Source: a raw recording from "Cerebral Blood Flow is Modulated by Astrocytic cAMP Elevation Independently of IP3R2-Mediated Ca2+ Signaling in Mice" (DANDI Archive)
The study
The authors ask whether a rise in astrocyte cAMP changes the diameter of brain blood vessels in mice, and whether this needs calcium release through the IP3 receptor type 2 (IP3R2). A light-driven cAMP-making enzyme, bPAC, is used in cortical astrocytes. IP3R2 knockouts and startle or whisker stimulation serve as comparisons.

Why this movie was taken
It is one of several startle sessions in IP3R2 knockout and wild-type mice. This is a 14-week female knockout; somatosensory cortex is viewed from above with a one-photon macroscope. A red calcium indicator in astrocytes brightens as calcium rises; vessels are dark and single cells are not resolved. Left: fluorescence. Right: smoothed change from the first 30 s (mid-grey none, white brighter, black dimmer; -5% to +5%), with each pixel's slow trend removed, so slow real changes may be lost there. The whole recording, 0 to 370 s, is shown as 186 frames about 2 s apart, each averaging 10 raw frames (5 Hz), so brief events are blurred. Startle times are not stored; no blue-light pulse is listed. Blood volume, movement and bleaching also change brightness; motion is not corrected. Whether the mouse was awake and the scale are not recorded; orientation may be rotated or mirrored.

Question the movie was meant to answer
Does astrocyte calcium signal change during a startle session in a mouse lacking IP3R2, and if so when, where and in which direction?

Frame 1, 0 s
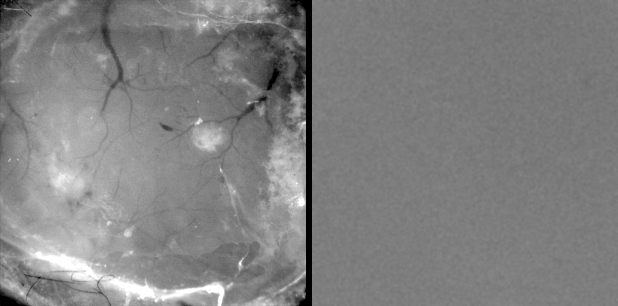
The astrocytes of this mouse's somatosensory cortex carry a red calcium indicator, and the network of pial vessels above them shows dark because blood absorbs the light. Astrocytes tile the cortex and wrap its vessels with endfeet. In wild-type mice, a startle makes locus coeruleus neurons release noradrenaline across the cortex. This acts on astrocyte alpha-1 receptors, which work through Gq to make IP3, and IP3 opens IP3R2 on the endoplasmic reticulum, giving a near-synchronous calcium rise over several seconds. This knockout lacks that channel, so the session asks what remains: calcium entry across the plasma membrane, other stores, or nothing. Noradrenaline can still reach beta receptors and raise cAMP, which this indicator does not report directly. Startle also dilates vessels, and added blood could dim the fluorescence without any fall in calcium.

At present the cortex appears to be at rest. The change map is uniform mid-grey with only fine grain, without a patch or vessel-shaped change, although this frame belongs to its own 30 s reference. The round bright patches beside the vessels are probably sites of dense indicator expression or altered tissue, since resting brightness alone does not measure calcium.

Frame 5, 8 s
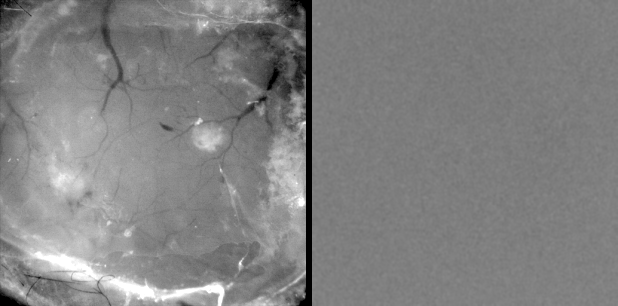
The astrocyte network stays at its resting calcium level over these 8 s. The change map keeps the same even mid-grey, with shifts between successive frames no larger than its grain, and no patch, spreading front or vessel outline appears. The pial vessels also keep their course and apparent width, so there is no sign of a large dilation that could be adding blood and masking a calcium rise.

This quiet does not yet tell us what losing IP3R2 does, because no startle is known to have been given and these frames fall within the reference period. Single astrocytes may still be active: in other studies, IP3R2 knockouts keep small calcium events in fine processes, probably fed by entry across the plasma membrane or by mitochondria. Such events, unsynchronised between cells, would average out here. What the flat map argues against is a coordinated, cortex-wide change of a percent or more.

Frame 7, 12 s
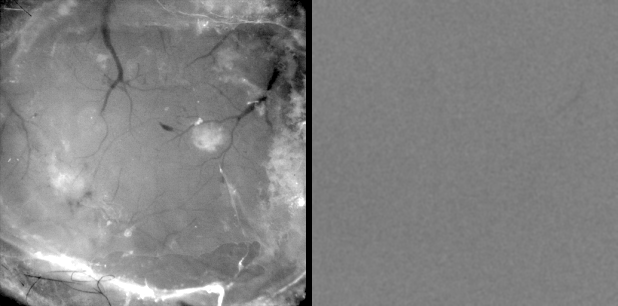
The astrocytes still show no lasting calcium change, but the blood above them probably fluctuates. At 10 s the clear cortex brightens by about 0.4%, while the margins outside it lift less than half as much, and the change is gone by 12 s. A change in illumination should raise both by a similar fraction, so a brief fall in light-absorbing blood is a likelier contributor. Astrocyte calcium could also rise broadly, but a coordinated response would normally take longer than one frame to decay.

At 12 s a faint, thin dark streak lies along the trunk of the large vessel near the cortex's edge, beside the branch that runs to the round bright patch. It was absent at 8 and 10 s. The vessel probably absorbs slightly more light there, through more blood or, if it is a vein, less oxygenated blood arriving after a short drop in inflow. A slight tissue shift could also darken one wall, though no matching bright edge is visible. One faint frame cannot settle it, and nothing marks a startle.

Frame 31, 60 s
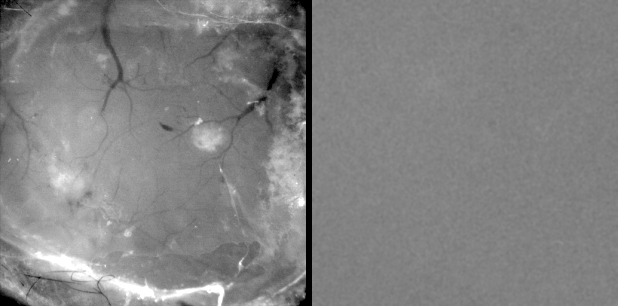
The astrocytes stay near resting calcium through the first minute, with no lasting rise or fall, while blood in the cortex seems to fluctuate spontaneously. The cortex dims by about 0.3% at 40 s, the edge vessel brightens along its trunk at 42 s, and the cortex lifts by about 0.3% at 44 s before returning to baseline by 46 s. The 44 s lift hardly touches the margins outside the clear cortex, so illumination alone is a poor explanation.

A dimming followed by a brighter large vessel could mean a short inflow of blood: more blood darkens the tissue, and if the large vessel is a vein, better-oxygenated blood then drains through it. The dark streak seen earlier on this vessel is absent at 20 s, so the same vessel has now changed in both directions. A small tissue shift remains possible. The pial vessels keep their apparent widths, giving no sign of a sustained dilation hiding a calcium rise.

Without a known startle, the absence of a lasting astrocyte rise could mean either that no stimulus came or that the knockout astrocytes did not respond to one.

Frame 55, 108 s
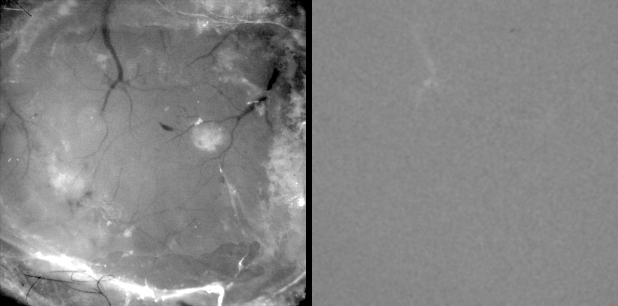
The cortex changes abruptly at 98 s, the first broad event that lasts. The clear cortex brightens by about 0.6% over its level just before, reaches about 0.7% above the reference at 102 s and is still raised at 108 s, with roughly half that change in the outer corners. The forking vessel first darkens along its trunk at 98 s, then brightens from 100 s, and the edge vessel joins it at 102 s. By 108 s the forking vessel's trunk and fork are clearly brighter than the tissue around them.

Such a sequence looks like an arousal or startle response, although no stimulus is marked. A quick fall in cortical blood volume would let more fluorescence through; if the large vessels are veins, their later brightening means less blood or better-oxygenated blood draining through them. In mice expressing GFP, which does not report calcium, movement onset alone gives a rise of about 1% tied to vessel constriction (PMC12119086). A weak astrocyte calcium rise through a source other than IP3R2 could add to the lift, and this map cannot separate the two. The raw image shows no clear change in vessel width.

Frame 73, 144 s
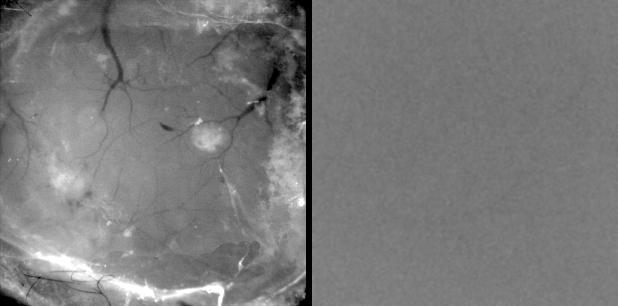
The cortex returns to baseline after its first lasting change. The broad lift ends between 110 and 112 s, after some 14 s, while the forking vessel's trunk and fork stay brighter at 114 s and fade into the grain by 120 s. A vessel that outlasts the tissue fits slowly clearing blood: if it is a vein, better-oxygenated blood absorbs less of the red emission; if an artery, slight narrowing is possible. Endfoot calcium confined to this one vessel is less likely. The tissue lift lasted long enough for a weak coordinated calcium response, so its rise cannot be dismissed as flicker, but blood could produce the same time course.

A faint trace along the trunk at 138 s is too weak to count as a second event. The cortex then lifts by about 0.4% at 142 s and dims by about 0.4% at 144 s. The dimming is much weaker outside the clear cortex and outlines faint, fine branching vessels, so added blood, perhaps in pial arterioles, explains it better than illumination or a fall in calcium.

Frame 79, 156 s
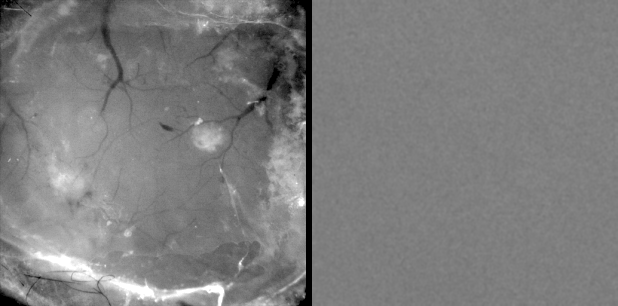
The astrocyte network shows no lasting calcium change from 144 to 156 s, and no large pial vessel shows a lasting change. The dimming at 144 s has more than half faded by 146 s. Because it was strongest over the clear cortex and traced fine branching vessels, it was probably a short pulse of extra blood rather than falling astrocyte calcium, which in a coordinated response takes several seconds to change and recover. A similar but more even dip at 154 s is gone by 156 s and shows no vessel outline, so illumination or a broad blood change could explain it.

These quick reversals are smaller and shorter than the change that began at 98 s. They look like spontaneous variation in blood content, as vasomotion would give, and they set the background against which a startle response must be judged. No delayed astrocyte rise has followed that earlier event. Small unsynchronised calcium events in single astrocytes would still go unseen.

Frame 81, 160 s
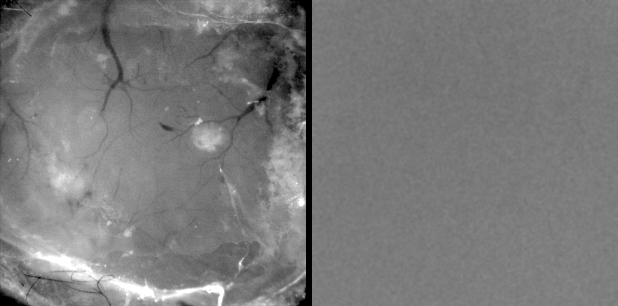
The cortex responds abruptly again, 60 s after the change that began at 98 s. At 158 s the clear cortex brightens by about 0.9%, against about 0.3% in the outer corners, and by 160 s it has fallen slightly below baseline. Fine branching lines stand out brighter still, including an arc across the cortex beyond the two round bright patches. These vessels are faint in the raw image, unlike the large dark ones, so they are probably pial arterioles, whose oxygen-rich blood absorbs less red light.

Illumination alone would not draw such lines or spare the margins. A brief drop in arteriolar and tissue blood is likelier, through narrowing or through pressure changes as the mouse moves; in other work, movement onset gives a broad and sometimes vessel-shaped rise of this size even with calcium-insensitive GFP (PMC12119086). Astrocyte or endfoot calcium could contribute, but its loss within about 2 s is unusually quick. The 60 s spacing hints at a timed stimulus, though two events cannot prove it.

The dimming at 160 s is stronger over the cortex than at its corners, as added blood would be.

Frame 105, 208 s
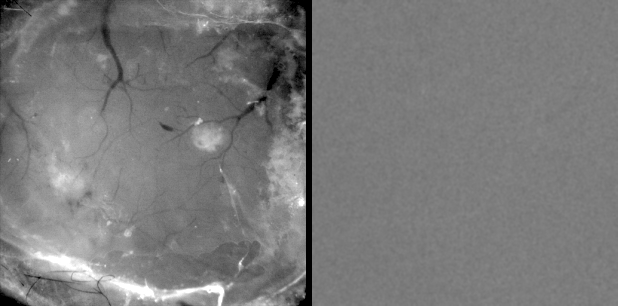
The large pial vessels answer the 158 s event before the cortex settles. At 162 s the forking vessel, the edge vessel and, faintly, a third vessel all brighten by about 0.15 to 0.2% more than the tissue around them, and the change is mostly gone by 164 s. A similar brightening followed the 98 s event. If these are veins, blood that is briefly better oxygenated or smaller in volume drains through them about 4 s after the tissue responds. This supports a repeated blood response to arousal or startle. The astrocyte field returns near baseline, with only a slight lift at 164 and 168 s, so a sustained calcium rise is not evident.

At 182 to 184 s the cortex dims by up to 0.4%. At 184 s the fine vessel arc that had brightened at 158 s is darker, while the forking and edge vessels are brighter. Opposite signs fit more blood in arterioles together with well-oxygenated blood in veins, a short spontaneous dilation, better than a tissue shift. It is gone by 192 s. A tiny bright spot at 200 s barely exceeds the grain, so it cannot be called an astrocyte event.

The pial vessels keep their apparent widths, so any diameter change is small.

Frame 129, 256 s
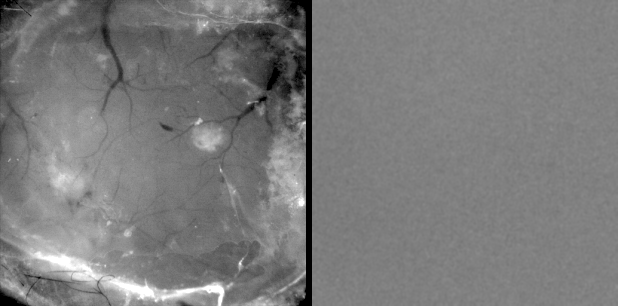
The cortex responds a third time, at 218 s, again 60 s after the last event. The clear cortex lifts by about 0.6% for one frame and falls back by 220 s; the fine branching vessels stand out brighter while the forking vessel's trunk is darker. At 222 s the forking and edge vessels brighten together, and the edge vessel still does so at 224 s. The fixed spacing makes a timed stimulus, presumably the startle, much more likely than chance vasomotion, although the times are not stored.

The order repeats: tissue and probable arterioles first, large vessels about 4 s later. Less blood in the tissue, followed by a pulse of better-oxygenated blood if the large vessels are veins, would explain it. The tissue then stays about 0.3% above its previous level for over ten seconds, with a peak of about 0.45% at 232 s, and is back by 236 s. A small IP3R2-independent calcium rise could have that time course, but so could a change in blood volume, which this indicator image cannot separate. Vessel widths again look steady.

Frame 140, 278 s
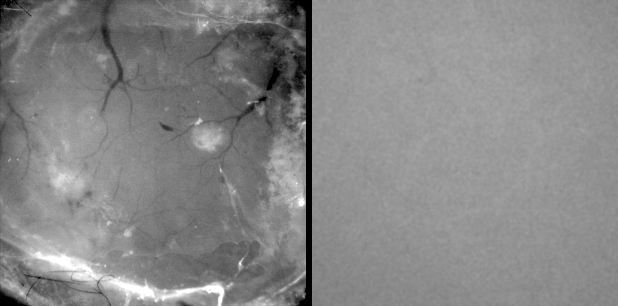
The cortex responds a fourth time at 278 s, exactly 60 s after the event at 218 s, so this lift probably marks another startle. From 260 to 274 s the field stays near or slightly below baseline. It then brightens by about 1.1%, the strongest lift so far, with less than half that change in the outer corners and no travelling front. The same fine branching vessels seen at 158 and 218 s brighten with it.

A near-synchronous calcium rise could look like this, and without IP3R2 it would need another source, such as entry across the plasma membrane. A sudden fall in blood volume is at least as likely, because the probable arterioles brighten more than the tissue beside them and the earlier lifts of this kind were lost within about 2 s. Endfoot calcium along those arterioles, or movement as the mouse startles, remains possible.

The forking vessel's trunk is faintly darker at 264 s, and small dark traces lie near its fork at 278 s, so its blood also varies between events.

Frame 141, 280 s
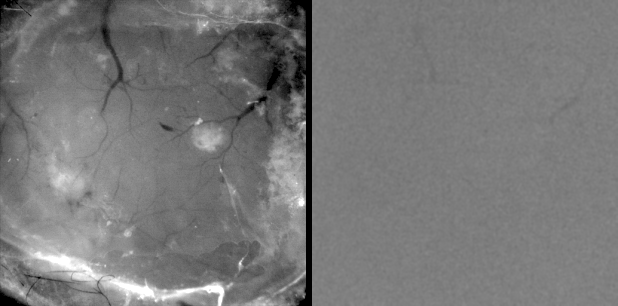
The broad brightening at 278 s is gone by 280 s, as it was after 158 and 218 s, so the astrocyte field again shows no sustained coordinated rise at this stage. A calcium response of the whole astrocyte network would normally take several seconds to decay, which leaves a brief fall in blood, or movement, as the likelier cause.

The two large pial vessels now change together. Thin dark traces follow the forking vessel's trunk down to its fork and the edge vessel toward the branch by the round bright patch, about 0.1 to 0.2% darker than their surroundings. Same-direction darkening at separate vessels fits a shared blood change. If these are veins, a short drop in inflow through narrowed arterioles would leave their blood less oxygenated; if they are arteries, they hold slightly more blood. A tissue shift remains possible, though no matching bright edges are evident. The raw widths look unchanged, so any diameter change is small.

Its timing ties this vessel change to the event at 278 s, but whether it is the start of a longer vascular response needs later frames.

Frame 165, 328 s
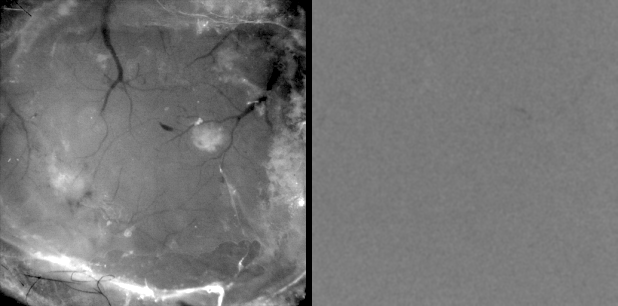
The paired darkening of the two large pial vessels reverses at once: at 282 s both are 0.2 to 0.25% brighter than their surroundings, with finer vessels joining them, and they stay brighter at 284 s before fading by 288 s. This is the same 4 s delay as after 158 and 218 s. If these are veins, a short drop in inflow followed by better-oxygenated blood would explain the switch. The cortex stays about 0.1 to 0.35% above baseline from 282 to about 296 s, a faint tail that blood or a weak calcium rise could produce, and then returns near rest.

Later changes follow no obvious stimulus. The cortex dims by about 0.4% at 316 s and 0.5% at 322 s, when the fine branching vessels darken too, so added arteriolar blood is likelier than falling calcium. The forking vessel's trunk darkens at 320 s. A short dark trace beside a fine branch near the round bright patch is visible from 316 s and persists to 328 s; slightly more blood there, or a small displacement next to the bright tissue, could explain it. The slighter dimming at 328 s is too weak to assign to blood, light or calcium.

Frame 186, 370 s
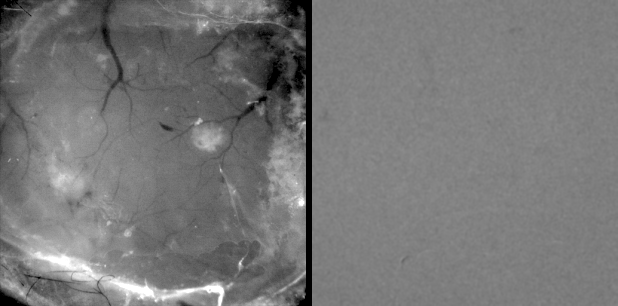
The cortex responds a fifth time at 338 s, on the same 60 s schedule, and its vessels show their clearest change. The forking vessel is already brighter around its fork at 330 to 336 s, so its blood varied before the event. The field lifts by about 0.7% at 338 s; at 342 s the forking vessel's trunk and first branches reach about 0.4% above their surroundings, together with the edge vessel and, faintly, a vessel beyond it. This large-vessel brightening is largely lost by 348 s. The tissue stays raised until about 354 s and then drifts below baseline before 370 s.

Brightening shared by separate vessels, without clear paired edges, fits a common blood change better than endfoot calcium. If these are veins, a brief flow increase could bring better-oxygenated blood; a smaller blood volume is another possibility.

The trace near the round patch has mostly faded by 342 s. A small dark mark at the bright cortical margin, from 348 to 370 s, probably reflects displacement.

Overall, this knockout cortex probably responded to five startles, each with a brief lift of 0.6 to 1.2%. How much is calcium remains unknown, because blood can produce the whole sequence and the times are only inferred.

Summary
Astrocytes tile the cortex and wrap its vessels. In wild-type mice, startle-released noradrenaline drives their calcium largely through IP3R2, the channel this mouse lacks. The cortex nevertheless brightened at 98, 158, 218, 278 and 338 s, exactly 60 s apart, so these are probably the startles. Each lift reached 0.6 to 1.2% within one 2 s frame and mostly collapsed in the next. A weaker tail, about 0.3%, lasted from 4 to 16 s. The lifts were less than half as strong at the margins outside the cortex. Fine branching vessels, probably pial arterioles, usually brightened with the tissue.

About 4 s after each event the large dark vessels, probably veins, brightened: mainly the forking and edge vessels, at 102 to 114, 162, 222, 282 and 342 s. Weaker changes of both signs came between events, such as the dips at 144, 184 and 322 s, when the fine vessels darkened. The forking trunk's width did not visibly change, so blood content or oxygenation probably varied.

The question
Yes, the signal changed: upward, over the whole clear cortex, at about 98, 158, 218, 278 and 338 s, without a travelling front. The times are inferred from the regular spacing; two other knockouts and one of two wild types show lifts on the same schedule. Whether calcium rose is not settled. The quick reversal and vessel patterns favour blood, and calcium-insensitive GFP shows a similar rise of about 1% when mice begin to move (PMC12119086). No large, sustained astrocyte response appeared. That agrees with the nearly flat average astrocyte calcium of Itpr2 knockouts at locomotion onset (PMC12293227). However, the wild types showed no larger lift here, so this measurement does not isolate the role of IP3R2. Small, slow or unsynchronised calcium changes could be missed.

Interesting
1. Tissue and probable arterioles changed first, large vessels about 4 s later. Between events, too, cortical dimming tended to precede large-vessel brightening by about 2 s. Arterioles may narrow and reopen, sending better-oxygenated blood into the veins. Confidence is moderate for blood and low for the mechanism. Two-wavelength reflectance, vessel diameters at high speed, and movement tracking would test it.

2. The 4 to 16 s tail has the time course expected of astrocyte calcium. It could be IP3R2-independent entry or lower blood volume. Confidence is low. A calcium-insensitive red protein in the same astrocytes, an alpha-1 blocker and logged startle times would separate them.

3. The round bright patches rose with the surrounding cortex, without a distinct response of their own. They may be sites of dense indicator expression, or reactive or altered tissue. Confidence is low. Two-photon imaging, GFAP staining and a noradrenergic agonist would show whether their astrocytes are healthy and responsive.

